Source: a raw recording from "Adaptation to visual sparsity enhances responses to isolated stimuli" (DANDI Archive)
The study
The authors image genetically targeted motion-vision neurons in the optic lobe of living, head-fixed flies viewing light and dark patterns, and ask whether and how these neurons adapt to stimulus sparsity (contrast changes rare and isolated, or dense). The optic lobe is built of repeating columns, neighbours serving neighbouring points of the visual field.

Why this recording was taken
It is one of many across cell types and flies, not chosen for what it shows. Female, 2-7 days old; Mi1 neurons (ON-pathway medulla cells; driver R19F01) express GCaMP6f (brighter = more calcium) and the light-gated activator Chrimson. One plane. Top: fluorescence. Bottom: difference from each pixel's clip median (grey none, white brighter, black dimmer). The clip is about 59 s, starting 7.9 min into a 10 min recording; 168 frames, each averaging 3 raw frames, about 0.36 s apart (rate inferred). Background subtracted, smoothed; no bleaching correction. Stimuli, any activating light and their times are not recorded; scale unknown; orientation may be rotated or mirrored. Speckle is photon noise; paired black and white edges may be motion, faint stripes stray stimulus light.
Question for this movie: does Mi1 calcium fluorescence change during this minute, and if so where, when, in which direction, and locally or across the field?

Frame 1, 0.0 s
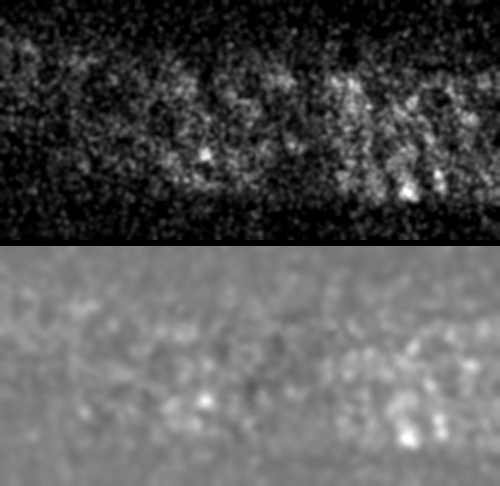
The field is a slice through medulla neuropil, where Mi1 neurons repeat about once per column, so neighbouring patches of signal should report neighbouring points in the fly's view. In other work, Mi1 receives glutamatergic input from L1, a lamina cell that hyperpolarizes to light. Mi1 inverts that sign, so it depolarizes to brightening, calcium enters, and its cholinergic terminals drive T4 motion detectors. The inversion needs the glutamate-gated chloride channel GluClα, yet Mi1 tolerates losing it cell by cell, and GABAergic inhibition shares the task (PMC6845231). Mi1 arbors lie near layers M1, M5 and M9/10; which of them this slice holds is not recorded, though layers 8-10, where the arbors form the largest mass (PMC6079023), are likely. GCaMP6f reports calcium with a lag of tenths of a second. The study asks whether such signals adapt to how sparse contrast changes are.

At this moment calcium is unevenly distributed. The Mi1 processes form a patchy band, stronger toward one end, and a few compact sites stand out: a neighbouring pair near one margin of the band and a smaller one farther along. Raw brightness mixes calcium with GCaMP expression and focus, but these sites also exceed their own clip medians, so they are probably transiently raised, perhaps in terminals or arbors of a few columns. A weaker elevation surrounds the pair, while much of the remaining band is near median. Visual drive, spontaneous activity, Chrimson activation, slow bleaching or tissue movement could each contribute; one frame cannot separate them.

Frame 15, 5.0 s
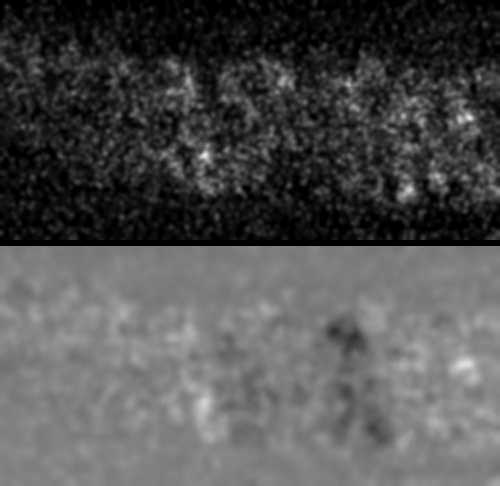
Mi1 calcium is fluctuating on a scale of about a second, and different places do so out of step. The marginal pair weakens until 1.1 s, brightens again at 3.2-4.3 s and falls to near its median by 5.0 s, so it rises repeatedly rather than decaying from one transient; steady bleaching cannot explain that. Signal is also broadly higher at 1.8 and 3.2 s, so part of the change is shared across the band.

The clearest local event is a loss. From 3.9 s a narrow strip capped by an arched arbor slips below its median, and by 4.6-5.0 s it is far below across the whole band while its neighbours stay near or above theirs. That shape suits one column losing calcium. Local darkening could do this: L1 would depolarize, release more glutamate and inhibit Mi1; GABAergic inhibition, for example from C2 cells (PMC13211874), is another possibility. Sideways movement is far smaller than the strip, so it explains little.

Fine fibres leave the band only at the margin that bears the bright pair. Mi1 sends nothing beyond M10, so this fibre margin probably faces the outer medulla, and the arched margin M10. No stimulus timing ties the loss to vision or Chrimson.

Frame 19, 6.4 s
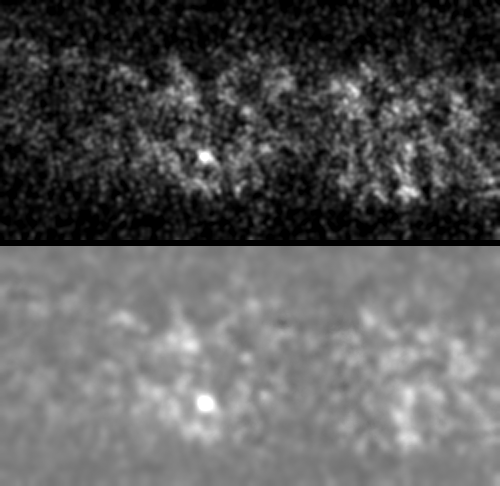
The narrow strip of Mi1 processes regains its calcium. The loss is still clear at 5.7 s, reduced mainly to a remnant in the arched cap by 6.0 s, and gone by 6.4 s, so the dip lasts roughly 2 s and ends within about 0.7 s. Because the strip dims and recovers in place while neighbouring structures barely move, movement explains little of it. Renewed brightening at that point in view would do this: L1 hyperpolarizes, releases less glutamate and frees Mi1 from inhibition. That is a guess without stimulus times.

Some distance along the band, one compact site climbs steadily from 5.3 to 6.4 s, probably a varicosity or arbor of one or a few cells. By 6.4 s, surrounding arbors and columns beyond the recovered strip are also above median. A moderate shared rise is therefore layered on local events; common drive or a small focus change could cause it.

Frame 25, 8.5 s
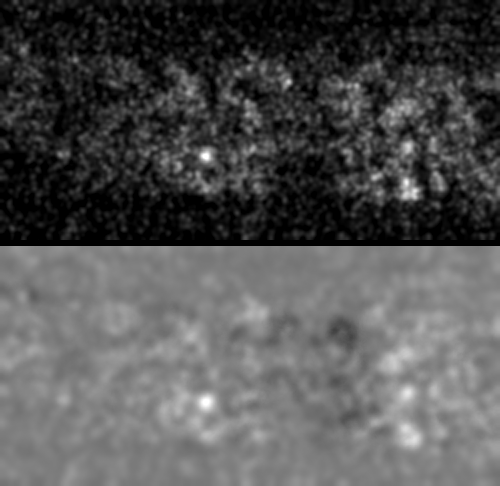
The Mi1 processes in what appears to be the same narrow strip lose calcium again, so the recovery at 6.4 s was brief. The strip's upper end is already below median at 6.7 s, weakens as a deficit around 7.1-7.5 s, and darkens again from 7.8 to 8.5 s, when patches at several depths are low. Depth-spanning loss in one place fits one or two columns being inhibited repeatedly, perhaps by L1 glutamate during local dimming, though the upper patch changes shape, so slight movement may contribute.

The arbors on either side behave differently. The compact site that had been climbing stops rising but stays above median with frame-to-frame flicker, and a site at the band's margin stays raised, strongest near 7.5 s. The broader elevation seen from 6.4 to 7.5 s fades unevenly by 8.5 s. Calcium thus falls locally while neighbours stay high, which bleaching or uniform Chrimson drive alone would not produce.

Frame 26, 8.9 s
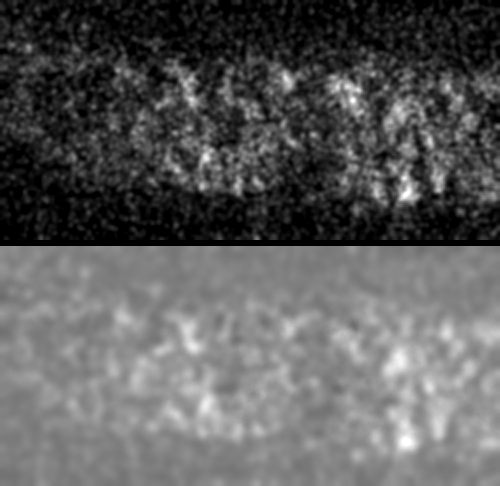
The Mi1 processes in the narrow strip recover again, this time within one 0.36 s step: the arched cap goes from clearly below median to above it, and the patches beneath return to or slightly above theirs. Release from L1's glutamatergic inhibition would fit, with GCaMP6f fast enough to report it, but that remains a guess.

Recovery comes with a patchy rise over much of the band, including arbors on both sides of the strip and a column-like process beside the still-raised marginal site. The step is therefore largely shared, and only the strip started from a deficit. The compact site that had been climbing keeps its overall signal but loses its sharp peak and looks elongated, so its calcium has probably not fallen. Several structures look stretched across the band, as a brief tissue or focus shift would do. That makes this rapid recovery weaker evidence for local inhibition than the earlier dip.

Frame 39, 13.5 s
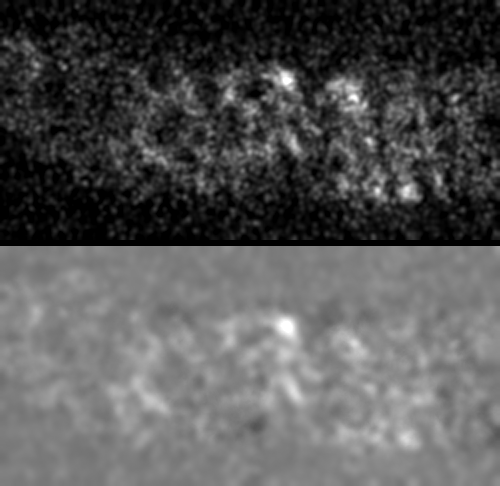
Mi1 calcium stays high for several seconds in the columns around the marginal site, then falls there as it rises in a column on the other side of the narrow strip. The strip dims a third time, more mildly, at 9.6-9.9 s, is back by 10.3 s, and afterwards stays mostly at or above its median. Meanwhile the marginal site stays raised, and by 12.8 s it is joined by column-like processes and a broad rise that includes the strip.

Between 12.8 and 13.5 s about two thirds of that broad elevation disappears. The mid-band compact site, raised since the clip began, falls to about its median, so columns far apart lose calcium together. Over the same steps a compact site near the arched margin brightens sharply together with an elongated process nearer the fibre margin. Their shared time course suits parts of one Mi1 arbor, perhaps newly depolarized by local brightening. Sites hold position, arguing against a large sideways shift, but the surrounding texture changes too, so a focus shift could explain part of this switch.

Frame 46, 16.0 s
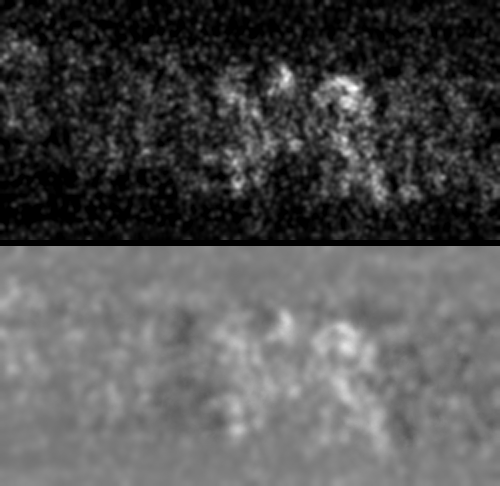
Mi1 calcium becomes concentrated in about three neighbouring columns while tissue on either side falls below its median. The compact site's column is active first. The next is the strip that dimmed earlier: its arched arbor flickers at 14.2 s, climbs from 14.9 s and peaks at 15.3 s, and by 15.6-16.0 s a raised process runs from it to the fibre margin. The column on the compact site's other side also rises through its depth. The mid-band site stays below its median from 13.8 s, and the long-raised marginal site sinks to slightly below its own. Local brightening could excite this group, and inhibitory surrounds like those described for medulla neurons in other work (PMC13211874) could lower its flanks; without stimulus times, that is a guess.

The compact site brightens at 14.9 and 15.6 s but is weaker at 15.3 s, when its neighbour peaks. Its partner nearer the fibre margin follows it weakly, consistent with one cell's arbor. Structures change shape between frames, so a focus shift may contribute to this fast flicker, but less easily to the slower rise beside it.

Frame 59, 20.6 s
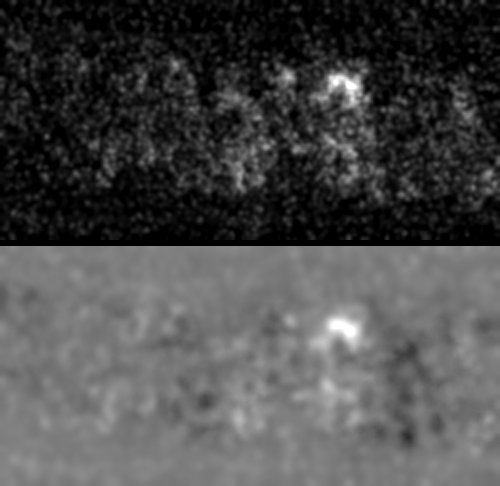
Mi1 calcium narrows from a group of columns to mainly one. The column on the compact site's far side peaks first, at 16.7 s, when a thin fibre continuous with it brightens beyond the fibre margin, probably that cell's axon; the column shrinks to a strand by 17.4 s and is near median by 18.5 s. The arched column then takes over. The arch and the processes beneath it climb together, strongest at 17.8-18.5 s, and by 20.6 s the arch remains high while the processes have largely faded. Calcium may therefore clear or be driven differently in parts of one arbor, although a neighbouring cell or focus could contribute. The compact site brightens again at 18.5-19.2 s, then falls to its median by 19.9-20.6 s.

The column on the arch's other flank is around its median at 17.4 s, then drops through its depth from 18.5 s and stays low. Mid-band columns on the opposite side are also below median, less deeply. Antagonism around the active column could do this; so could a light-dark edge or weakening drive to most columns. Such opposite, sustained changes are hard to attribute to bleaching or uniform Chrimson drive.

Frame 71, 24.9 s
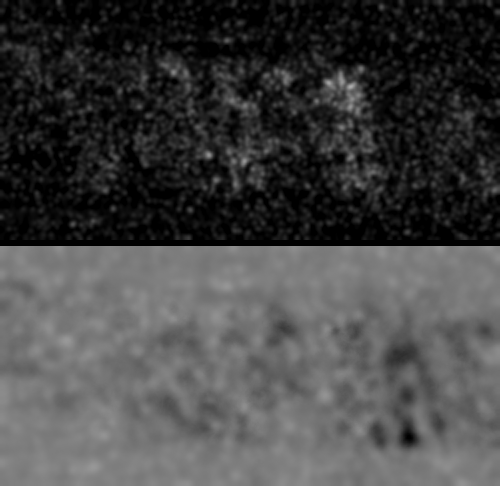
The arched arbor's column ends a seven- to eight-second episode of raised calcium. The arch dips at 21.3 s, peaks again at 22.0 s, loses most of its rise within one step by 22.4 s, and is below its median by 24.9 s, though still the brightest structure. GCaMP6f decays within tenths of a second in other neurons, so the episode probably needed continued or repeated drive. Its decline could mean fading excitation, renewed inhibition or adaptation; stimulus times would be needed to choose.

The compact site beside the arch switches below median by 21.3 s and stays lower, while the column beyond it rises slightly at 22.0 and 23.4 s. The column on the arch's other flank keeps falling, and at 24.9 s its deficit resolves into stacked patches spanning the column, as expected if one Mi1 arbor loses calcium throughout. Because this deficit deepens after the arch's activity ends, antagonism from that column alone explains it poorly. It belongs to a gradual decline shared by most of the band since about 20 s, as if drive to many columns were weakening together; slow focus drift could add to it.

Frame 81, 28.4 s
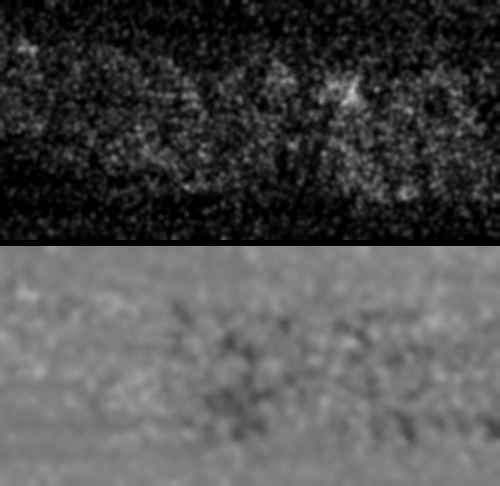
The arched arbor's column has a second, brief calcium rise while most of the band lies at its lowest, and its flanking column then largely recovers. The arch stays near or below its median until 27.3 s, then at 27.7 s it and a site beneath it brighten together, as expected if one Mi1 cell depolarizes; the arch is back below median by 28.0 s. The horizontal bands at 27.7 s could be stray stimulus light, but cannot by themselves explain so local a rise. The drive could be brief local brightening or spontaneous activity.

The flank's stacked deficit lasts from 24.9 to 27.7 s, through the arch's quiet and active phases alike, further weakening arch-driven antagonism. Mid-band columns, low for more than ten seconds, reach their minimum at about 26.6-27 s alongside it, so the deficit is largely shared across columns. At 28.4 s the flank's patches recover by more than half within one step, together with part of the far band, while mid-band columns remain low. Inhibition lifting across several columns would do this. The arch and surrounding texture change shape at 28.4 s, so a tissue or focus shift may exaggerate this recovery.

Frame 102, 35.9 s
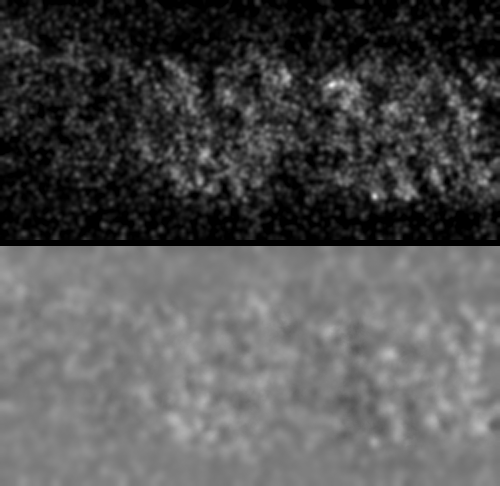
Mi1 calcium climbs slowly back across most of the band, interrupted by brief shared dips, while the arched column lags. Mid-band columns are mostly near their median by 29.8 s and above it by 35.9 s, and the far flank, deeply low at 28 s, reaches its own by about 35 s. Dips come at 28.8, 30.5-30.9, 33.7 and 34.8 s; the deepest, at 30.9 and 34.8 s, fall most in the arched arbor and sites of its column nearer the fibre margin. A shared drop in light could do this, as L1 cells depolarize and inhibit many Mi1 cells together. A focus shift is also plausible, because the brightest structures lose most.

Between the dips the columns do not recover equally. From 30 to 35.5 s the arch is nearly always below its median, touching it only at 34.1 s, whereas mid-band columns regain signal and the upper arbor beside the arch brightens briefly at 31.2 and 33.4 s, so a uniform cause is not enough. At 35.5 s the arch is low while the band is not; by 35.9 s its crest returns to median but processes beneath it stay low. Repeated recovery argues against bleaching.

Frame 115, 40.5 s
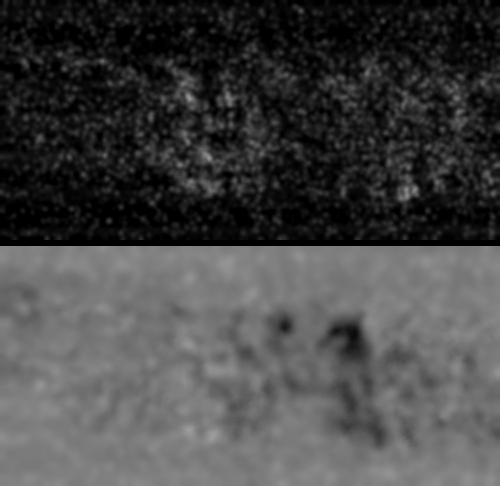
The Mi1 arbors in the arched column lose calcium abruptly after several seconds of lagging behind their neighbours. From 36.6 to 39.8 s the column flickers, reaching its median or slightly above at 36.9 and 38.7 s and dropping clearly below at 38.0 s, while columns on both sides are mostly at or above theirs. The upper arbor beside the arch dims first, at 39.4-39.8 s, and the arch follows at 40.1 s. By 40.5 s the arch and the processes beneath it are at their lowest of the clip so far.

The last step, from 40.1 to 40.5 s, is nearly band-wide: far-flank columns and the mid-band compact site fall by similar amounts, the latter from well above its median to about it. The arched column ends deepest because it had already begun to fall. Local dimming and inhibition could start the loss there, followed by a shared drop in drive. Without a bright flank, a sideways shift is unlikely, but focus could produce part of the shared step. The irregular spacing of these shared dips gives no clear stimulus rhythm.

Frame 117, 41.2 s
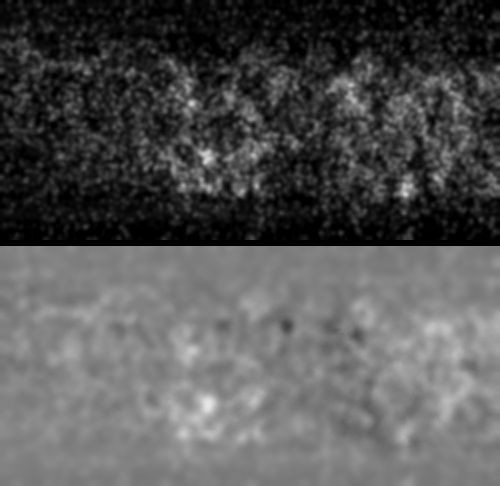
The Mi1 arbors of the arched column regain most of their calcium within about 0.7 s. At 40.8 s the arch's deficit has shrunk and weakened, and by 41.2 s only small low spots remain there, with the processes beneath slightly below median. The dip is therefore brief, and bleaching cannot explain it.

Recovery comes within a rise shared by most of the band. Columns on the arch's far flank and mid-band arbors, including a bright compact site already rising at 40.8 s, go clearly above their medians, while the arched column only approaches its own. A shared brightening could relieve inhibition of many Mi1 cells while a weaker local suppression persists. The upper arbor beside the arch is the last to start recovering, still deeply low at 40.8 s and below median at 41.2 s, so its column probably shares that suppression. It stays in place, which argues against a sideways shift, but a return of focus could produce part of the broad rise, as could Chrimson drive.

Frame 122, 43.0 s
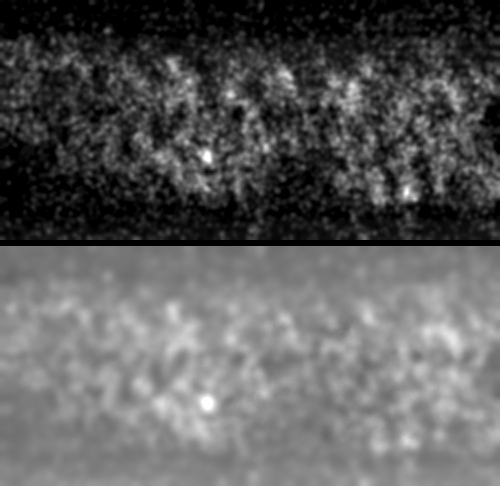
The arched column's Mi1 cell stays suppressed for over a second while its neighbours are active, then joins them in a rise across nearly the whole band. Its crest is clearly below median again at 41.5 s, weakens as a deficit at 41.9 s and deepens at 42.2-42.6 s, so the recovery at 41.2 s was partial and temporary. Columns on its far flank and mid-band arbors stay mostly above median throughout, which supports local inhibition, perhaps through L1 glutamate or GABA, over a uniform cause. The upper arbor beside the arch rises by 41.9 s but dips at 42.6 s, so it is partly independent.

Between 42.6 and 43.0 s fluorescence rises through most of the band, including previously quiet far columns, and the arch passes from below to slightly above its median. The tissue-free margins barely brighten, arguing against simple stray light. Shared brightening or Chrimson drive could depolarize many Mi1 cells, but structures also sharpen, so refocusing may contribute. The mid-band compact site stays raised and flickers in place, strongest at 42.2 and 43.0 s.

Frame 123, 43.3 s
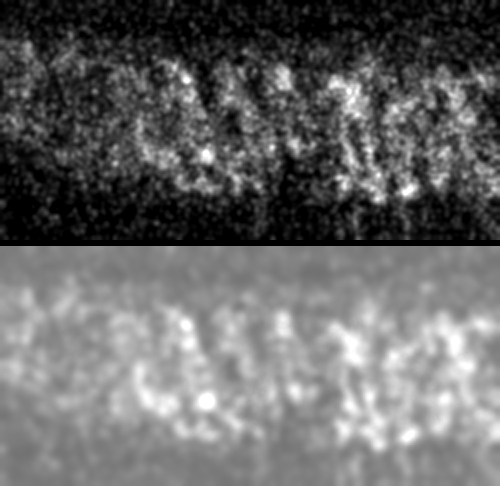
The arched column's Mi1 cell now joins the shared activation strongly: within one 0.36 s step its arch and the processes beneath it go from slightly to far above their medians, all the way to the fibre margin. Columns on its far flank and the upper arbor beside it also rise, as do mid-band arbors, while the far columns rise less although they reach their highest level so far. The response is therefore nearly band-wide but unequal, and the arch's earlier suppression has been lifted or overcome. Shared brightening could do this, with L1 releasing less glutamate and many Mi1 cells depolarizing together; Chrimson drive is equally possible.

Faint fibres also light up beyond the fibre margin, about one per column, probably the axons of the active cells carrying the same calcium rise. Processes look sharper, so refocusing may add to it. The mid-band compact site holds its position and gaps between columns stay dark, arguing against a large sideways shift or a uniform addition of stray light.

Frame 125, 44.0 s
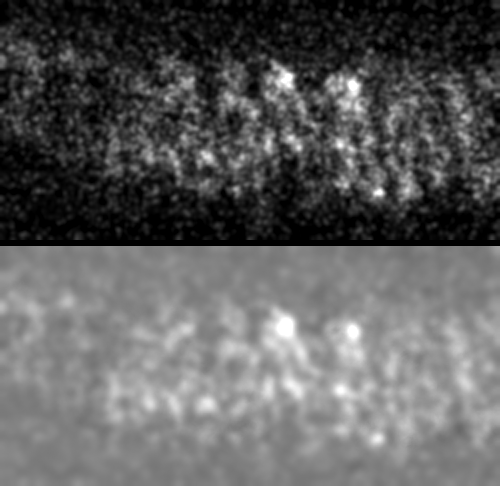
The shared Mi1 activation is brief: it peaks around 43.3 s, and within about 0.7 s most columns lose roughly half of their extra calcium, leaving a few more active. The far-flank columns fall by about half but remain raised. In the arched column the crest and the processes beneath ease only slightly and stay far above median, while the site nearest the fibre margin loses almost half. GCaMP6f decay after a short drive could account for the shared fall, whether the drive was brightening or Chrimson.

The upper arbor beside the arch does the opposite. It brightens further at 43.7 s and stays high, and by 44.0 s an oblique process links it towards a raised site nearer the fibre margin, as expected if parts of one Mi1 arbor share calcium. Prolonged drive to these two columns, perhaps local brightening, would explain why they outlast the rest. Simple defocus or a uniform Chrimson pulse fits less well, although changing texture and loss of the fibres beyond the margin suggest that focus contributes.

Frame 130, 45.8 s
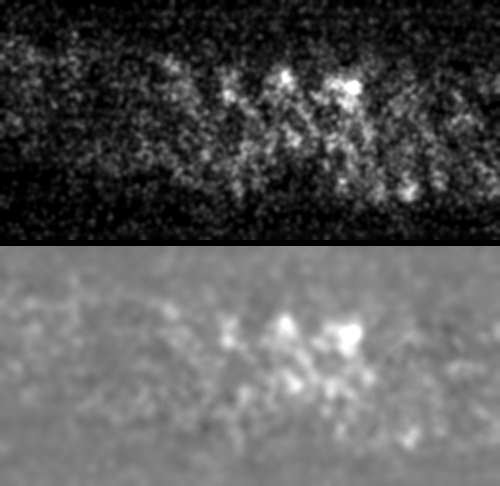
Mi1 calcium narrows to two neighbouring columns, the arched one and the one beside it, as the rest of the band relaxes after the shared activation. Mid-band arbors, including the compact site, fade towards their medians by about 45.1-45.8 s. The two upper arbors stay far above theirs throughout, and the sites beneath them remain raised though uneven. Parts of each column staying active together is what one depolarized Mi1 cell per column would show.

The pair is not locked in step. The upper arbor beside the arch is strongest around 44.0-44.4 s and then slowly declines, whereas the arch's crest broadens by 44.4 s, eases by 45.4 s and is large again at 45.8 s. Elevation lasting about two seconds outlives typical GCaMP6f decay, so drive to these columns probably continues, perhaps from persistent local brightening; in other work Mi1 calcium holds a plateau while light stays on (PMC13211874). A single uniform Chrimson pulse explains this poorly, though uneven Chrimson expression could matter. Focus may alter the shapes, but both sites hold position.

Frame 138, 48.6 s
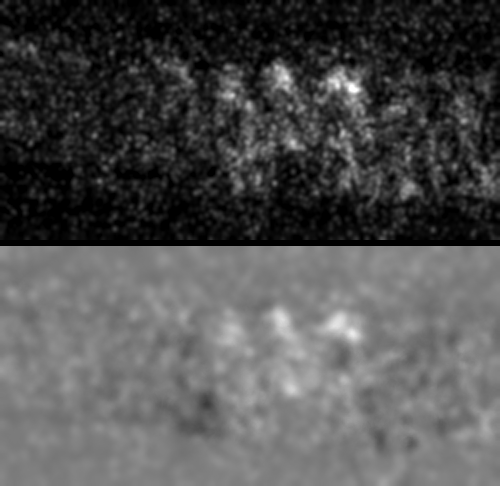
Calcium in the two neighbouring Mi1 cells stays high until about 47.6 s; then the arched cell loses half of its rise within 0.7 s while its neighbour declines more gradually. At 46.9 s both ends of each column are bright with paler processes between them, strengthening the reading of one depolarized cell per column. Processes beneath the arch fade from 47.2 s, sooner than the crest. By 48.6 s both upper arbors are only moderately raised and a low spot has appeared just beneath the crest, while the neighbour keeps its partner nearer the fibre margin.

An episode of over four seconds implies continued drive, such as lasting local brightening. The unequal falls suggest that each column's drive or inhibition changes separately, though adaptation or focus could contribute.

Meanwhile mid-band processes, already back at their medians by 46.2 s, drop below them from about 47.2 s, before the arch falls, and are lowest at 48.6 s. Far-flank columns are still raised at 47.6 s and fall to slightly below median by 48.6 s. Renewed inhibition on either side is possible, but the different onsets argue against a single uniform cause.

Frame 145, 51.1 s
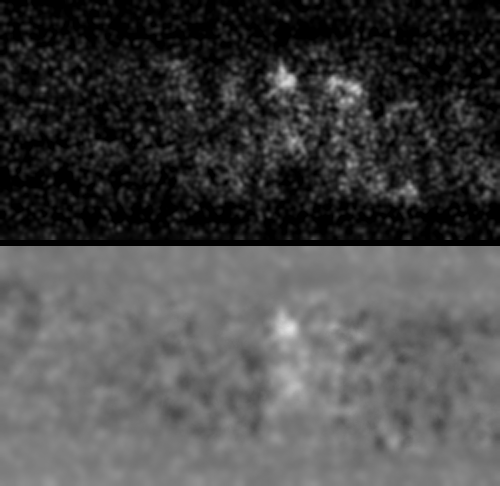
Mi1 calcium narrows from two neighbouring columns to one. The arched column and the one beside it stay raised until 49.7 s, when a thin process runs from the arch's crest to the fibre margin, probably a stretch of one Mi1 cell's axon and arbor. Both upper arbors then fall to near their medians by 50.4 s. The arch stays there, but the arbor beside it recovers from 50.8 s and is strongly raised at 51.1 s, with a paler partner beneath it. That fits renewed drive to one cell, perhaps from local brightening, and separate control of the two columns.

As this cell recovers, columns on both sides become patchily low, more symmetrically than in the earlier one-sided deficit. Surround antagonism could do this, but the band has been declining gradually and much of the lowering is already present at 50.4-50.8 s, so broader dimming or other inhibition is as plausible. Blurring at 50.4 s suggests that focus exaggerates the joint fall, though it explains the lasting one-column difference less well.

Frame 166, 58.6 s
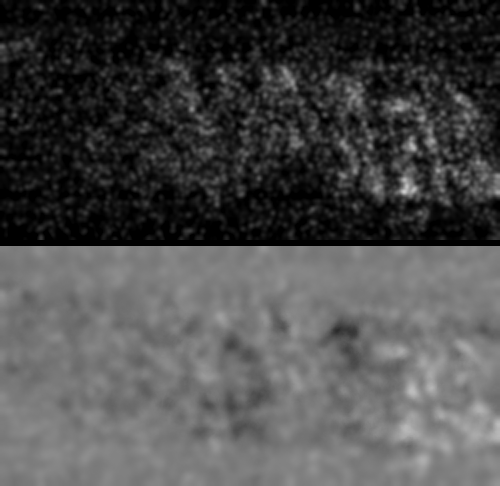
Mi1 calcium passes from column to column, ending on the arched column's far flank. The arbor beside the arch loses most of its rise by 52.5 s. The arched column becomes active again: its site nearest the fibre margin rises first, at 51.8-52.2 s, while the crest is low, and by 54.0 and 55.0-55.4 s crest, processes and margin site are raised together. The adjoining flank column and mid-band columns stay low meanwhile. By 56.1-57.5 s most of the band is below median and the arch drops most. Weaker drive could do this, though blurring suggests that focus contributes.

Between 57.5 and 58.6 s the far-flank Mi1 cells rise through their columns, while the arch and mid-band processes stay low. This reverses the pattern seconds before. Brightening confined to those viewing directions, with inhibition persisting elsewhere, is a plausible guess; bleaching cannot produce it.

Over the minute, the largest change is therefore slow and shared by mid-band, far and flank columns: high until 12.8 s, lowest near 27 s, highest at 43.3 s and low again by 57 s. The arched group departs from it, staying active for seconds after both peaks, about 30 s apart. Without stimulus times, none of this demonstrates adaptation.

